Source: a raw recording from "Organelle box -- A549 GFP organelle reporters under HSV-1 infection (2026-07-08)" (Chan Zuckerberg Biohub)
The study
Live A549 human lung adenocarcinoma cells, each well carrying one GFP-tagged organelle marker, were left uninfected or given mCherry-tagged herpes simplex virus 1 at MOI 3 and imaged on a spinning-disk confocal every 3 h.

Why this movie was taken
It is one of 21 infected fields (wells B5, C5) filmed with this marker, alongside 14 uninfected fields (A5, D5); it was not chosen for what it shows. Top left: GFP-ATP1B3, a plasma membrane marker, as the archive's maximum projection, which may not span the cells' whole depth. Top right: label-free phase reconstructed from brightfield, one plane. Bottom left: the virus's mCherry, which fills infected cells, one plane. Bottom right: Hoechst (DNA), one plane. Seven frames, at 0, 3, 6, 9, 12, 15 and 18 h after virus was added; 0.351 µm per pixel. Fluorescence is reduced in size and shown at gamma 0.7 with fixed contrast; the brightest parts can saturate. Bleaching, drift and focus are uncorrected. Cells can move, divide or detach unseen between frames, and fields of one well may overlap.

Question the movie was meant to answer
Over 18 h after virus is added, what, if anything, changes in the plasma-membrane marker, cell shape, viral mCherry signal and nuclear DNA, and when?

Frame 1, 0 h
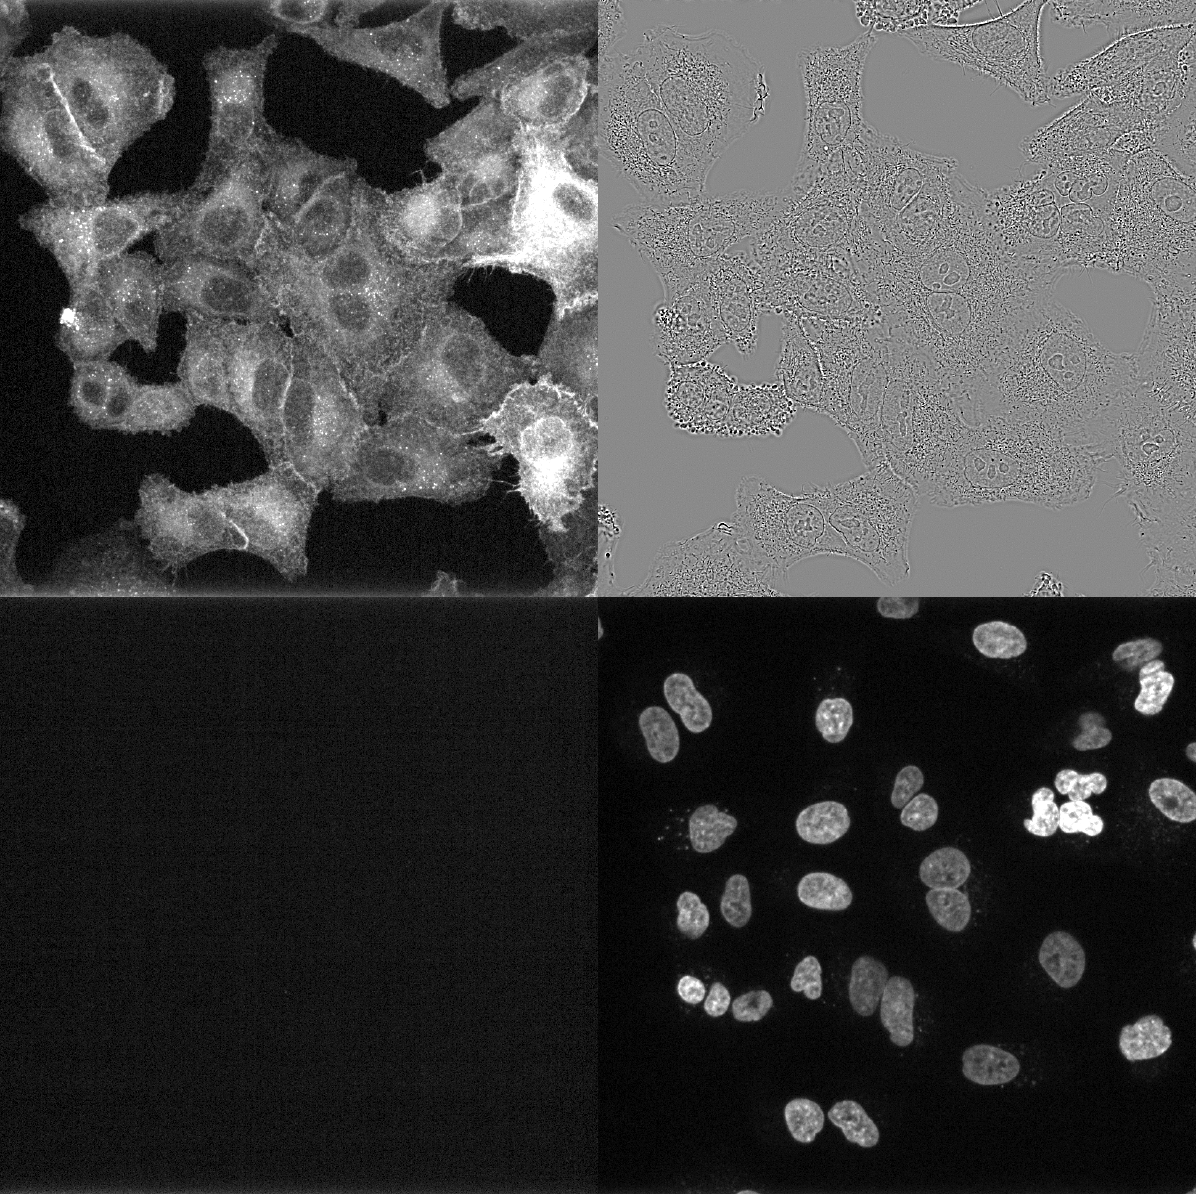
These A549 cells are lung epithelial cells growing as a flat, incomplete sheet, and each carries GFP on ATP1B3, the β3 subunit of the Na⁺/K⁺-ATPase. The β subunit escorts the catalytic α subunit out of the ER to the cell surface, where the pump maintains the ion gradients that set cell volume and membrane potential. The marker therefore traces both the plasma membrane and the secretory and endocytic traffic that supplies it. HSV-1 is known to fuse with the cell, deliver its genome to the nucleus, transcribe and replicate there, and remodel chromatin, membranes and the cytoskeleton. The experiment asks when those effects appear.

At 0 h the cells look uninfected. There is no mCherry above background, as expected before viral gene expression, though this cannot tell us which cells have already bound virus. Most cells are well spread and joined to neighbours, with ATP1B3 concentrated along some contacts, in fine protrusions at free edges and in scattered puncta that are probably endosomes or Golgi-derived carriers. Expression varies, with a few very bright cells. Most nuclei are oval with textured DNA and clear nucleoli. Some are already lobed, including a bright cluster, and a few cells are compact and granular, so these traits alone cannot later be credited to the virus.

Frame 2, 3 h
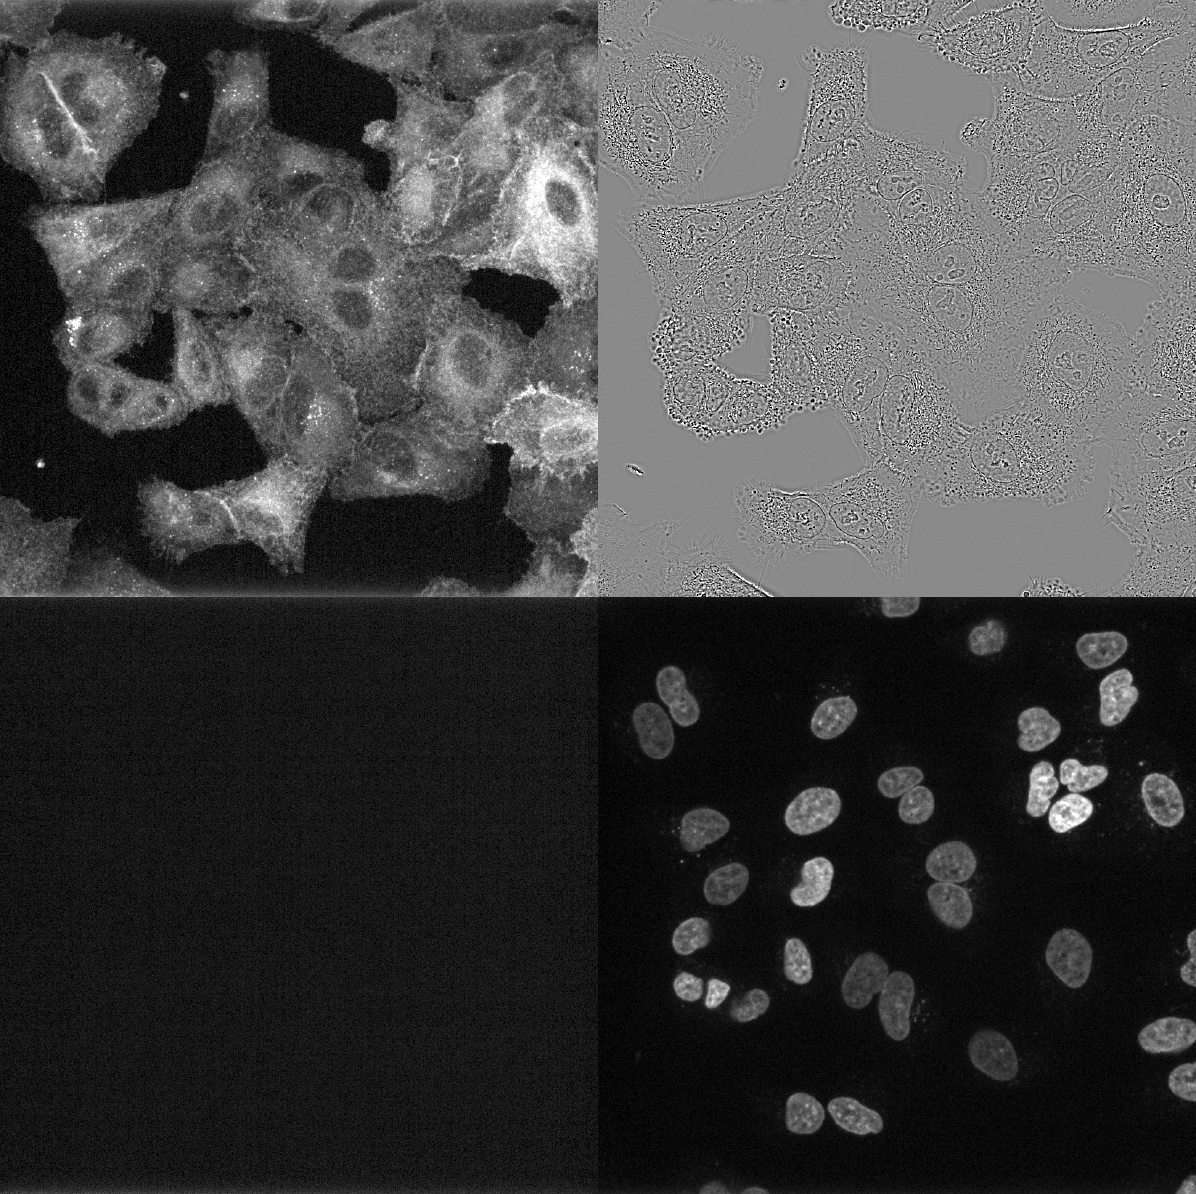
The cells still behave as a living, motile epithelial sheet, with no visible sign that viral gene expression has reached the reporter. mCherry remains at background in every cell. Immediate-early HSV-1 transcription is usually under way by 3 h in permissive cells, so this silence probably reflects the time needed to express, accumulate and mature the fluorophore. It does not show that the virus failed to enter.

Meanwhile the cells crawl and spread. Neighbours at the left edge broaden and come together, and others shift into or out of view at the right. The long ATP1B3-rich contact of the upper-left pair persists, but the very bright right-hand cell has lost much of its intense edge, perhaps through spreading, trafficking or focus.

In the bright cluster, one lobed nucleus has become nearly oval, so at least some lobing is reversible. Hoechst is dimmer in many nuclei, but bleaching, dye loss or nuclear flattening could explain that. Nucleoli and textured DNA persist, with no consistent chromatin rearrangement.

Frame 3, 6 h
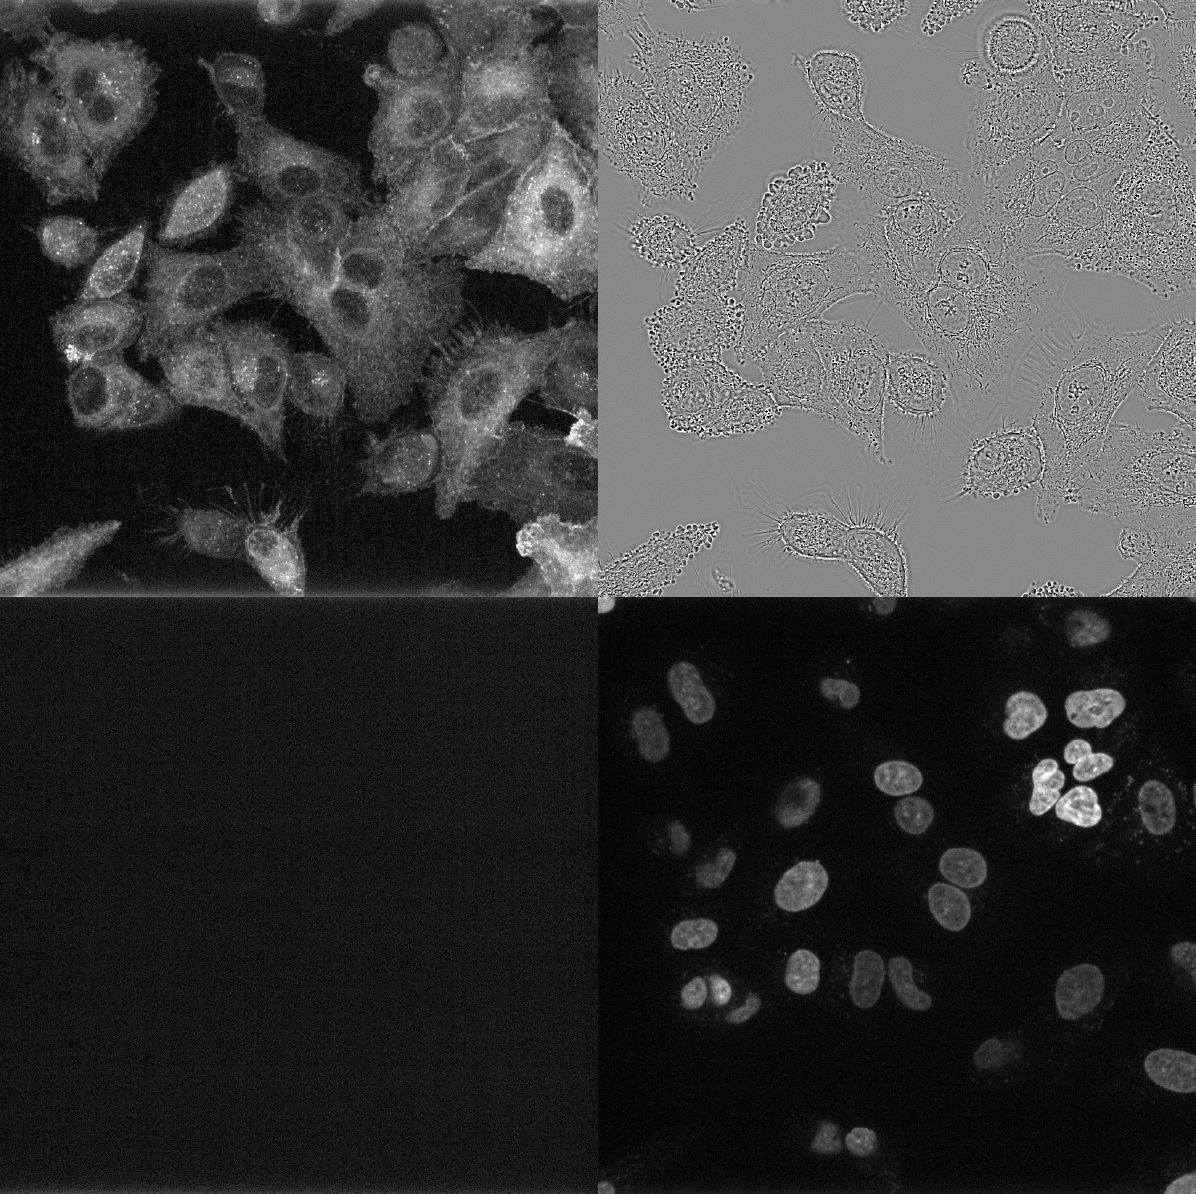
The sheet is now coming apart. Many cells pull in their margins, thicken and lose neighbours while mCherry is still at background, so shape changes before the reporter appears. The lower pair contracts from spread to compact, leaving long ATP1B3-positive retraction fibres, which are membrane tethers still anchored at old adhesion sites. A right-hand cell leaves a similar comb of fibres, and several left-hand cells become spindle-shaped or rounded. This probably reflects contractility outpulling weakened adhesion. Uninfected fields spread further over these hours and other infected fields contract too, so the inoculum or early infection is the likely cause; the HSV-1 protein ICP0, for one, dismantles microtubules in infected Vero cells (PMC2882321).

ATP1B3 falls at the same time, by about 30% per cell area in 3 h against about 10% in uninfected fields, so loss of the pump subunit also precedes the reporter. The upper-left pair loses its bright seam, whereas the large cell with two apposed nuclei stays flat and some upper-right contacts persist. Puncta stand out in several contracted cells, perhaps from endocytosis or simply the smaller footprint.

The lower pair's nuclei shrink with their cells. Some others are dim and blurred, probably lifted out of the Hoechst plane. Many retain textured DNA, with no consistent viral pattern.

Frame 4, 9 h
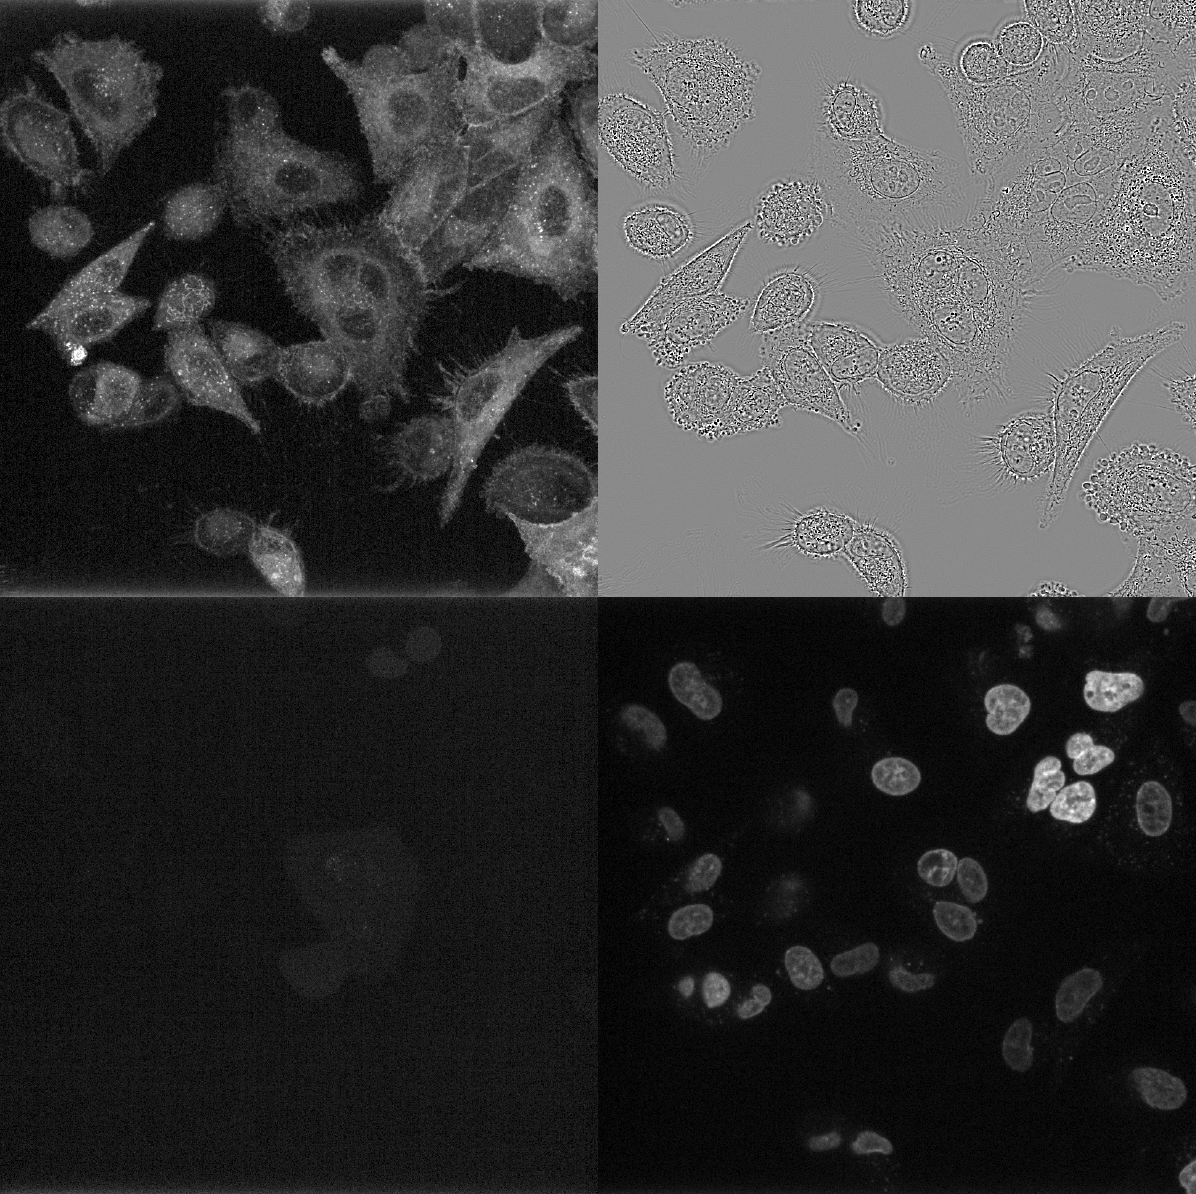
Viral gene expression has now produced enough mCherry to see. A faint signal fills the large central cell, the rounded cell beside it and two small round cells at the upper edge of the sheet. The upper two were probably born from the single round cell there at 6 h, since each is smaller and they are equally faint, but no division was caught.

The central cell may be an early syncytium. A third nucleus has joined its pair, the ATP1B3 seam between the neighbours is gone, and mCherry spreads through the shared outline. HSV-1 glycoproteins can drive such fusion, though overlap is possible. One of its nuclei has patchier Hoechst with dark interior areas, perhaps early chromatin displacement by viral replication.

Contraction spreads through many mCherry-negative cells: a flat left-hand cell rounds up, its ATP1B3 forming a network, perhaps folded surplus membrane, and its nucleus leaves focus. The right-hand cell narrows to a spindle. Reporter brightness therefore does not predict shape, and the upper-right contacts still hold.

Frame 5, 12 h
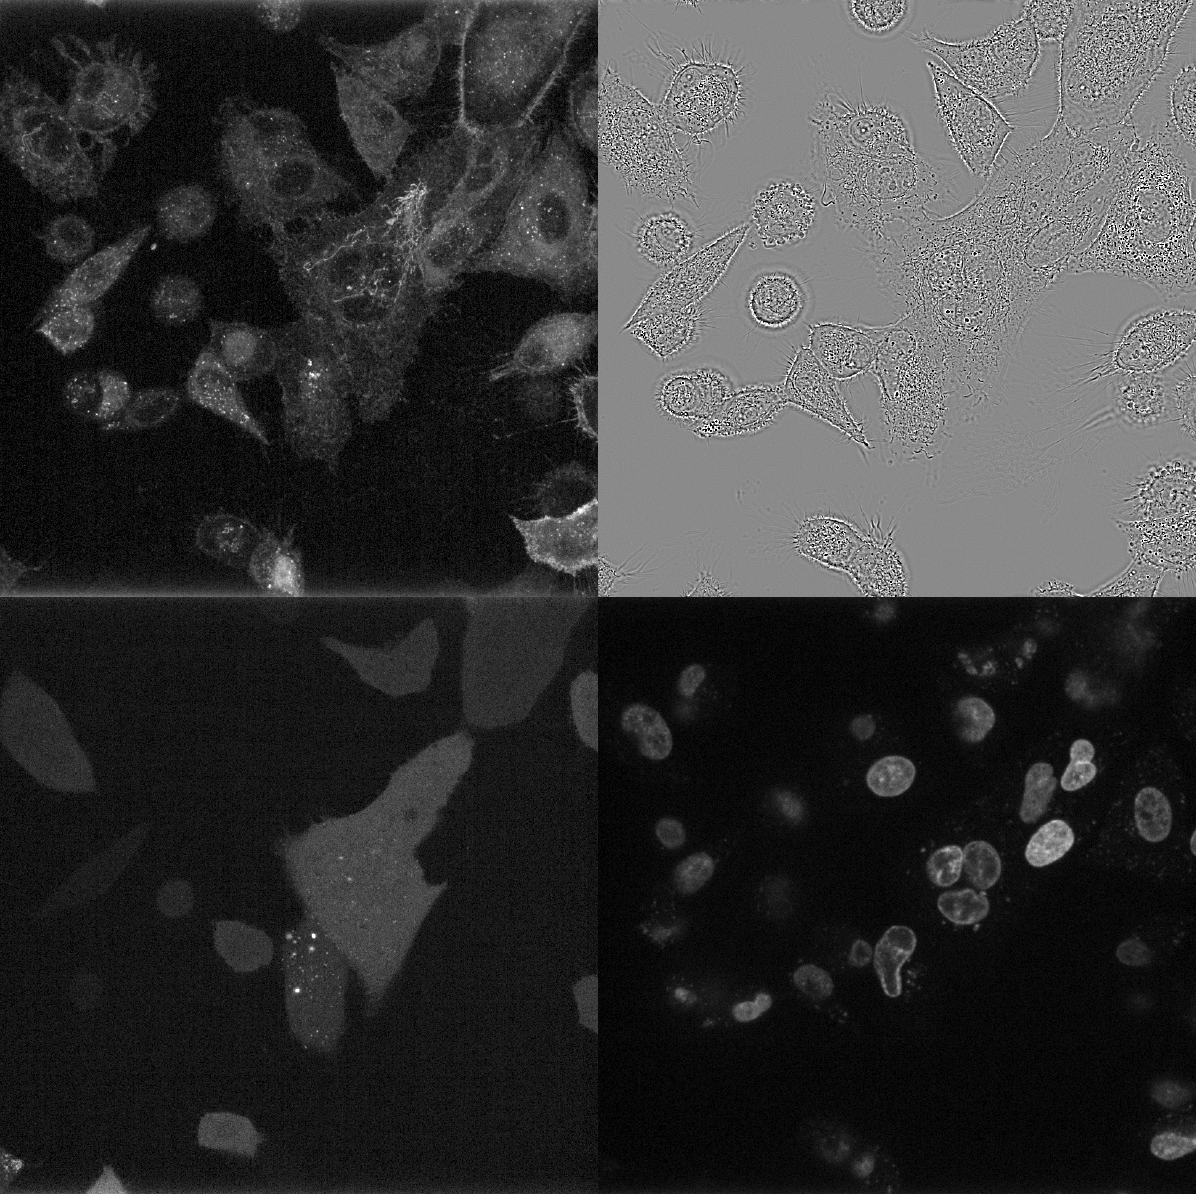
Viral gene expression is now widespread: about fifteen cells or cell masses contain mCherry, at very different levels. The central mass is brighter, and its mCherry now extends into an arm toward the upper-right contacts, suggesting further fusion, though spreading or overlap remains possible. Between the mass and the arm, ATP1B3 gathers into a branching network with strands reaching around the nuclei, probably folded or internalised membrane from a collapsing contact. The loss is local: bright ATP1B3 seams still outline the large mCherry-positive cell at the arm's tip.

The nucleus now inside the arm belonged to the bright cluster. Its Hoechst drops by about 60% and its texture smooths at unchanged area, while two cluster neighbours outside the mCherry fall only 20–25%. This fits chromatin loosening once that cell joins the infected cytoplasm, though focus may contribute.

Shape partly follows the reporter. The formerly rounded cell below the central mass and the left-edge cell spread out, and the two round upper cells give way to one spread outline containing two nuclei, perhaps by fusion. Reporter-negative cells, including the flat upper-left cell and right-hand spindle, contract onto retraction fibres. Compact positive cells keep this from being a rule.

In the lower re-spread cell, DNA lines the rim of a bent, dark-centred nucleus. Central nuclei show milder rims, consistent with viral replication compartments displacing chromatin. That cell's mCherry puncta may be aggregates or lysosomes.

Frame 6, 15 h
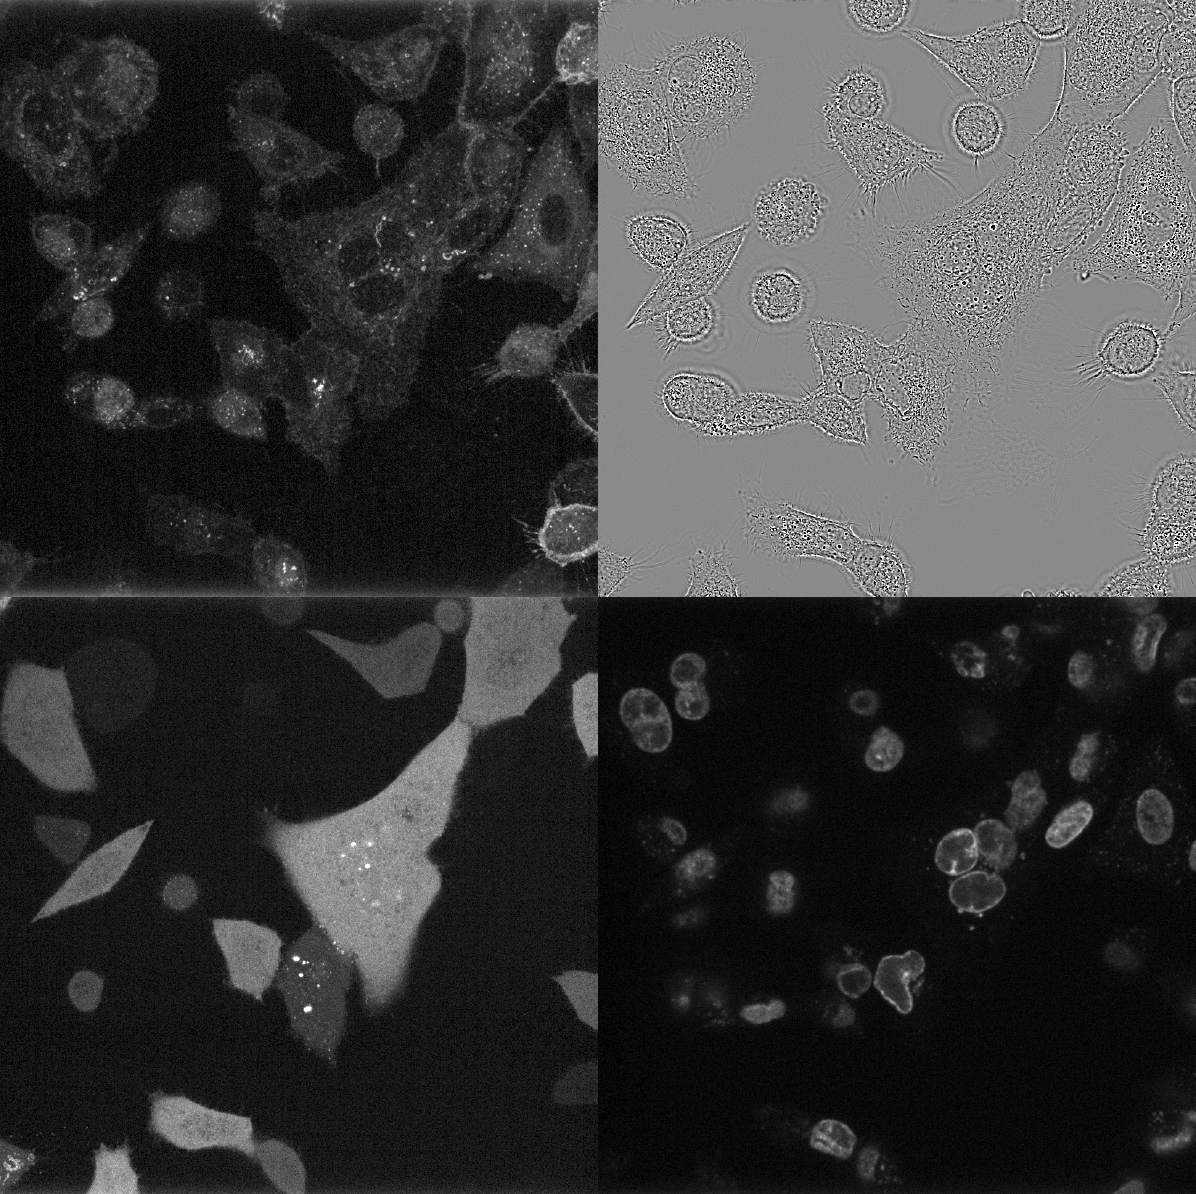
Viral gene expression now dominates the field: reporter protein accumulates in every clearly mCherry-positive cell, and faint signal appears in others, including the upper-left cell that has spread from a fringed ball into a broad disc. The central mass is among the brightest, and its mCherry is even into the arm, supporting one shared cytoplasm; the arm's nucleus has moved up against the other three. Much lower signal in the touching lower cell, and a dark line and lower brightness at the upper-right cell, argue that neither is freely exchanging protein with it.

Chromatin margination spreads. DNA now rims two central nuclei, the nuclei of the upper-left pair and a small ring-like nucleus beside the lower cell, as expected if growing viral replication compartments displace it; margination is known to build up with compartment growth (PMC6832731). The arm's nucleus instead stays dim and smooth, without a clear rim.

ATP1B3's branching network breaks down into short curls and puncta, probably through internalisation or fragmentation. mCherry puncta also brighten in the central mass.

The shape split strengthens: several positive cells spread, including one of the lower pair that had been compact since 6 h, while negative ones round up or contract onto fibres, including the right-hand spindle. Yet the flat, negative right-hand cell and small round positive cells remain exceptions.

